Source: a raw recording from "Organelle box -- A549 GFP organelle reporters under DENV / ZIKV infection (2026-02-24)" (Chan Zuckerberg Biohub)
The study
Live A549 human lung adenocarcinoma cells, each well carrying one GFP-tagged organelle marker, are imaged in 3D every 6 h on a spinning-disk confocal, with dengue virus, with Zika virus or uninfected (two wells).

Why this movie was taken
It is one of nine dengue fields with this marker, all from well C4; the collection allows organelle and cell appearance to be compared across conditions. Nobody chose it for what it shows, and it may be uneventful. Left: GFP-tagged ATG101, a marker for autophagosome formation sites, as a maximum projection that may not span the whole cell depth; gamma 0.7, fixed contrast, brightest parts can saturate. Right: label-free phase of the same field, one plane. 0.352 µm per pixel (each panel about 210 µm wide). Four frames only, at 0, 6, 12 and 18 h after the first; filming began a few hours after virus was added, exact delay and dose not given. No channel reports which cells are infected. Cells can move, divide or detach unseen between frames; bleaching, drift and focus are uncorrected. Fields of one well may overlap and are not independent replicates.

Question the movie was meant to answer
Do the distribution and brightness of the ATG101 signal, and the shape, number and arrangement of the cells, change over 18 h in a dengue-exposed well, and if so how?

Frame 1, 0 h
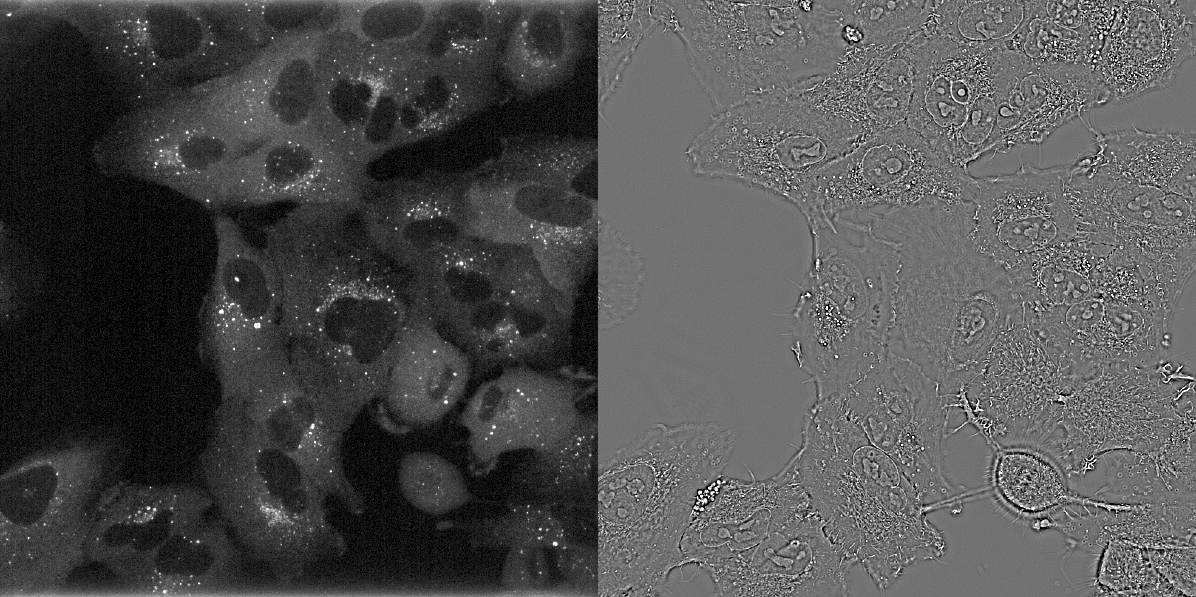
These are A549 lung epithelial cells carrying GFP-tagged ATG101, a subunit of the ULK1 kinase complex with ULK1, ATG13 and FIP200. In other work, most of this complex sits idle in the cytosol while mTORC1 is active; starvation or stress releases it to gather at ER-associated sites, where it helps start autophagosomes and then leaves, its partner ATG13 staying only about 3 min (PMC7138195). Puncta therefore report initiation sites, not completed autophagy or its flux. Dengue replicates on remodelled ER membranes and is known to engage autophagy (PMC3185800), so the experiment asks whether ATG101 and cell state shift as infection could progress.

At this first time point the cells form a spread, mostly flat sheet bordering open substrate. ATG101 is largely cytosolic and mostly excluded from nuclei, with small puncta in most cells, often clustered beside the nucleus; in a few cells they pack into a dense, finely textured patch there. Some nuclei are already lobed or multiple. Both features also occur in uninfected fields at this time, so neither marks infection. A cell at the free edge has several larger foci, possibly clustered sites or tag aggregates; the bright spot over its nucleus may lie above or below it in the projection. One cell has rounded up on thin processes and shows no clear nuclear exclusion, so it may be in mitosis, though no chromosomes are resolved and detachment or stress is possible. Because the virus is already present and infected cells are unmarked, these puncta could be basal autophagy or an early response.

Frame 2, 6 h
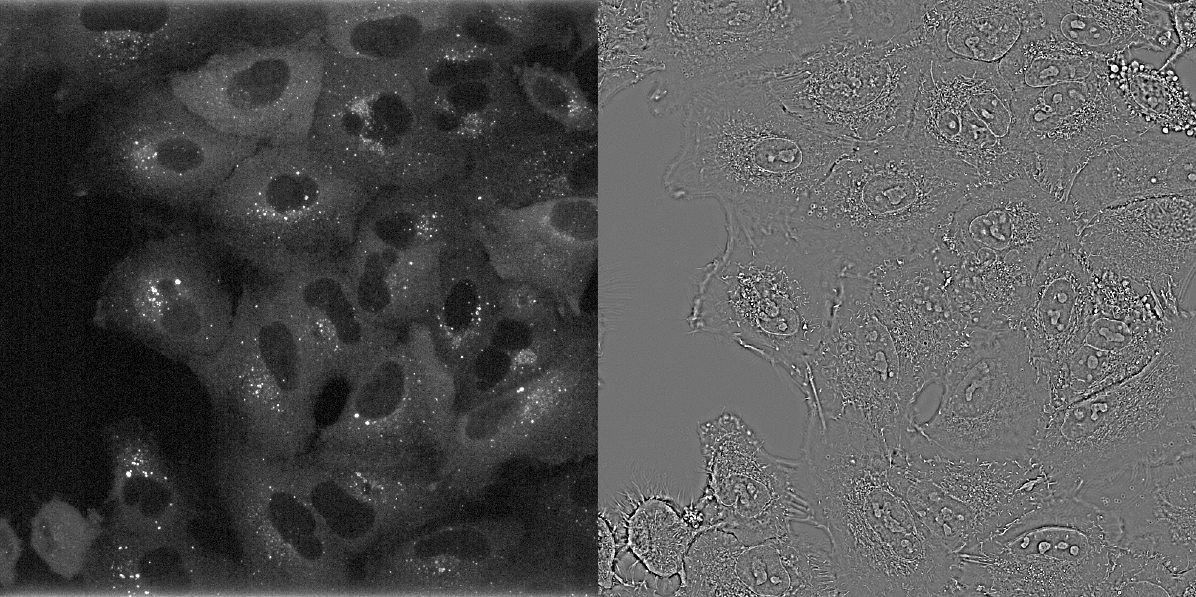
The sheet is closing up: over 6 h the cells have spread and moved into most of the gaps between them, leaving a small lens-shaped opening near the centre and the larger open substrate beyond the free edge. A549 cells normally migrate and spread this way, and uninfected fields close in the same fashion, so this needs no viral explanation.

The rounded cell is gone and flat cells occupy its place. It may have divided and respread, but detachment or migration was equally possible unseen. Another cell has rounded at the lower free edge, with fine retraction fibres; ATG101 fills it except for a faint dark bar, which could be a chromosome plate, although chromosomes are not clearly resolved. A cell in the upper sheet is packed with refractile vesicles or blebs, possibly stressed.

ATG101 remains cytosolic with puncta beside nuclei, and there is no surge in initiation sites: puncta number about 21 per 1000 µm² of cell, slightly below the roughly 25 at the start. One compact, finely textured patch sits beside a nucleus, like those at 0 h. The large foci persist in what is probably the same edge cell, now more spread. The typical diffuse signal around nuclei has barely changed, by a few percent; what has gone are some of the thickest, brightest cells, as expected if they flattened, so ATG101 is not being lost.

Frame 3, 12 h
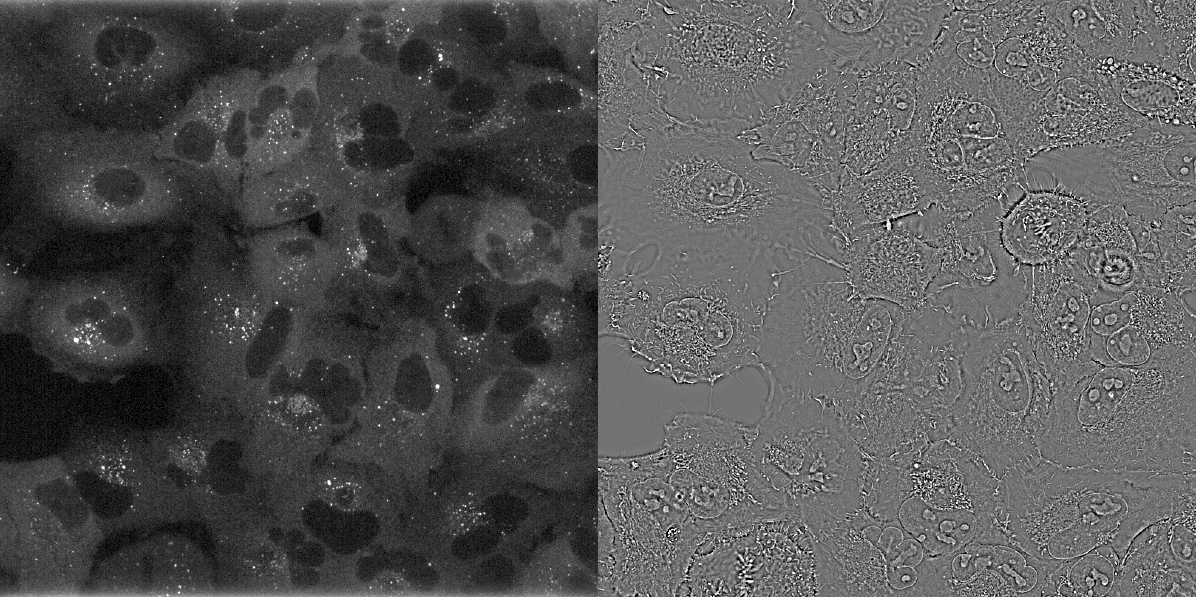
The cells are proliferating as the sheet closes: two are caught in mitosis, with condensed chromosomes visible as a cluster of short rods in a rounded cell on retraction fibres in the upper half, and gathered in a plate or rosette in a broad domed cell at the lower border. ATG101 spreads through both without the usual nuclear exclusion, as expected once the nuclear envelope has broken down. The upper one has few puncta and the lower only small scattered ones, neither with a juxtanuclear cluster. That fits work showing that CDK1 represses autophagosome initiation during mitosis (PMC7138195), though two cells prove little. A small refractile body beside the upper one could be a dying cell or fragment.

Spreading cells have shrunk the open substrate to a pocket at one side and filled the central opening. The earlier rounded cell at the lower free edge is gone and flat cells lie there, its fate unseen. In the upper sheet, two small neighbours with small nuclei share a narrow border and are probably recent daughters. A flat cell with refractile vesicles lies where the blebbing cell was and is probably the same one, so it seems to have survived.

In interphase cells ATG101 stays cytosolic with puncta beside nuclei, at about 24 per 1000 µm² of cell, close to the first frame. Textured juxtanuclear patches recur, as at 0 and 6 h. The edge cell, its nucleus now clearly lobed or multiple, still holds large foci, which favours aggregates or sustained clustering. Diffuse signal is steady, so bleaching is not eroding it noticeably. Nothing here is specifically viral.

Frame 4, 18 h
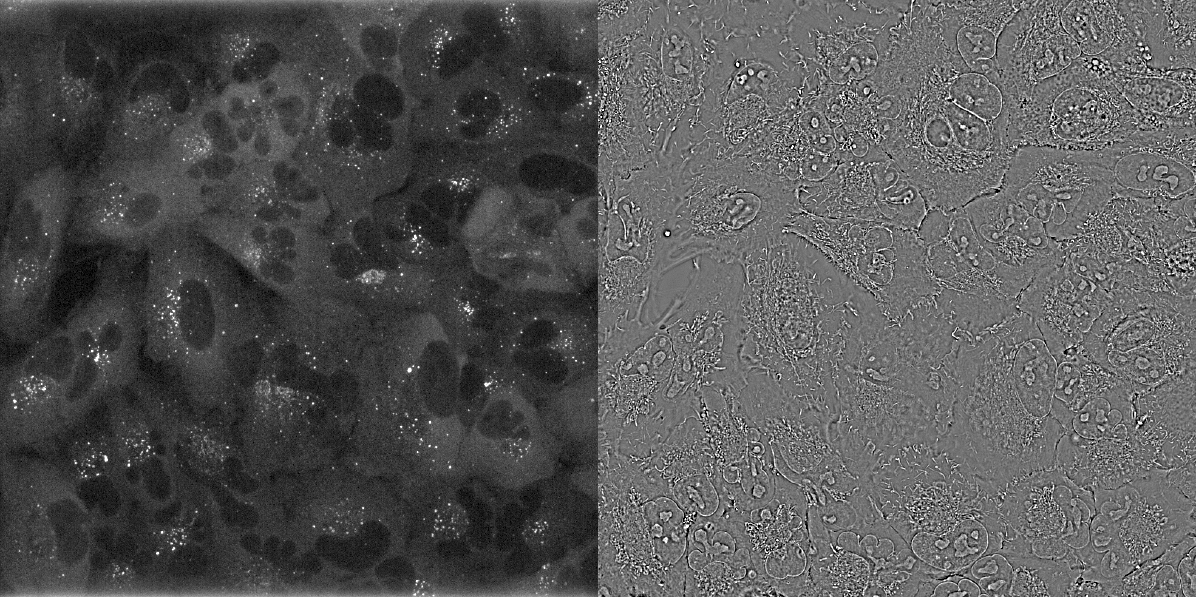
The A549 cells have closed the sheet almost completely: the pocket of open substrate is now occupied by cells, with thin fibres and faint lamellae spanning the remaining weakly labelled area. Both mitotic cells are gone, and flat interphase cells with nucleoli, several with divided or lobed nuclei, occupy those regions. They may have divided and respread, but no cleavage was recorded and daughters cannot be identified. No rounded cell or widespread detachment is evident now.

Many cells have strongly lobed or multiple nuclei, more conspicuous than at 12 h, including a group of small nuclear profiles in the upper sheet. Faulty mitosis or polyploidy could explain this, as could overlapping cells in the projection. Uninfected fields contain similar nuclei, even at their first time point, so infection need not be involved.

ATG101 remains mostly cytosolic, with compact clusters on one side of many nuclei, perhaps near the centrosome and Golgi. Puncta number about 25 per 1000 µm² of cell, the same as at the start, so there are more of them because there is more cell area, not because initiation per area has risen. They are somewhat more tightly grouped: about 17% have at least six neighbours within 4 µm, against 11% at 0 h, but uninfected fields span 8 to 19%. A textured patch persists in the lower sheet, as do large foci in what is probably the former edge cell or a neighbour; repeated assembly or stable aggregates fit better than single initiation events. Nothing here sets this field apart as dengue-infected.

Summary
A549 cells spread, migrate and divide until they meet neighbours. ATG101, in the ULK1 complex, is known to shuttle between an idle cytosolic pool and brief gatherings at ER-associated sites where autophagosomes begin. At 0 h the cells formed an open sheet with mainly cytosolic ATG101, kept out of most nuclei, and puncta near the nucleus. By 6 h they had spread into most internal gaps; by 12 h open substrate was reduced to a pocket, and by 18 h closure was almost complete. Rounded cells at 0 and 6 h were later replaced by flat ones. At 12 h two cells were clearly in mitosis, with condensed chromosomes and ATG101 no longer kept out of a nucleus; both were gone by 18 h, their divisions unseen. Puncta kept pace with cell area, at about 21 to 25 per 1000 µm² throughout. Textured juxtanuclear patches were present from 0 h. Lobed or multiple nuclei, also present at 0 h, became more conspicuous by 18 h. The typical cytosolic signal changed only by a few percent.

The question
Partly. The cells clearly became more numerous in the field and more crowded, closing the open substrate between 0 and 18 h; both division and immigration could contribute. Nuclear shape also appeared to change, most evidently at 12 and 18 h. ATG101 kept its distribution, brightness and density of puncta; the puncta were somewhat more tightly grouped at 18 h, but no more than in uninfected fields. There was no widespread rounding or detachment. Three uninfected fields from two wells, filmed the same way, show the same closure, lobed nuclei, juxtanuclear clusters and large foci, so nothing here can be assigned to dengue. A small effect is not excluded: infected cells are unmarked, few fields were compared, and filming began after virus addition.

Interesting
1. Lobed or multiple nuclei become prominent by 18 h, sometimes with ATG101 puncta in the hollow between lobes. Uninfected fields have them too, some at 0 h, which favours failed mitosis or polyploidy in this line. Pressure from perinuclear replication compartments, known for Zika (PMC13517270), is only a guess. The change is fairly clear, its cause uncertain. Test: DNA, lamin and viral dsRNA staining, with uninfected wells scored blind.

2. One probable edge cell keeps large ATG101 foci from 0 to 12 h, perhaps to 18 h. Its partner ATG13 stays at an initiation site only about 3 min (PMC7138195), so aggregates or repeated assembly are likelier; moderately sure. Uninfected cells also carry such foci. Test: imaging every few seconds, photobleaching recovery, and FIP200, WIPI2 and p62 staining.

3. The two mitotic cells at 12 h lack juxtanuclear ATG101 clusters, and one has few puncta. CDK1 is known to shut down autophagosome initiation in mitosis (PMC7138195), so the cell cycle may alter ATG101 more than any virus effect here. Low confidence, from two cells. Test: fast imaging through division with a DNA dye, counting puncta before, during and after, with and without virus.

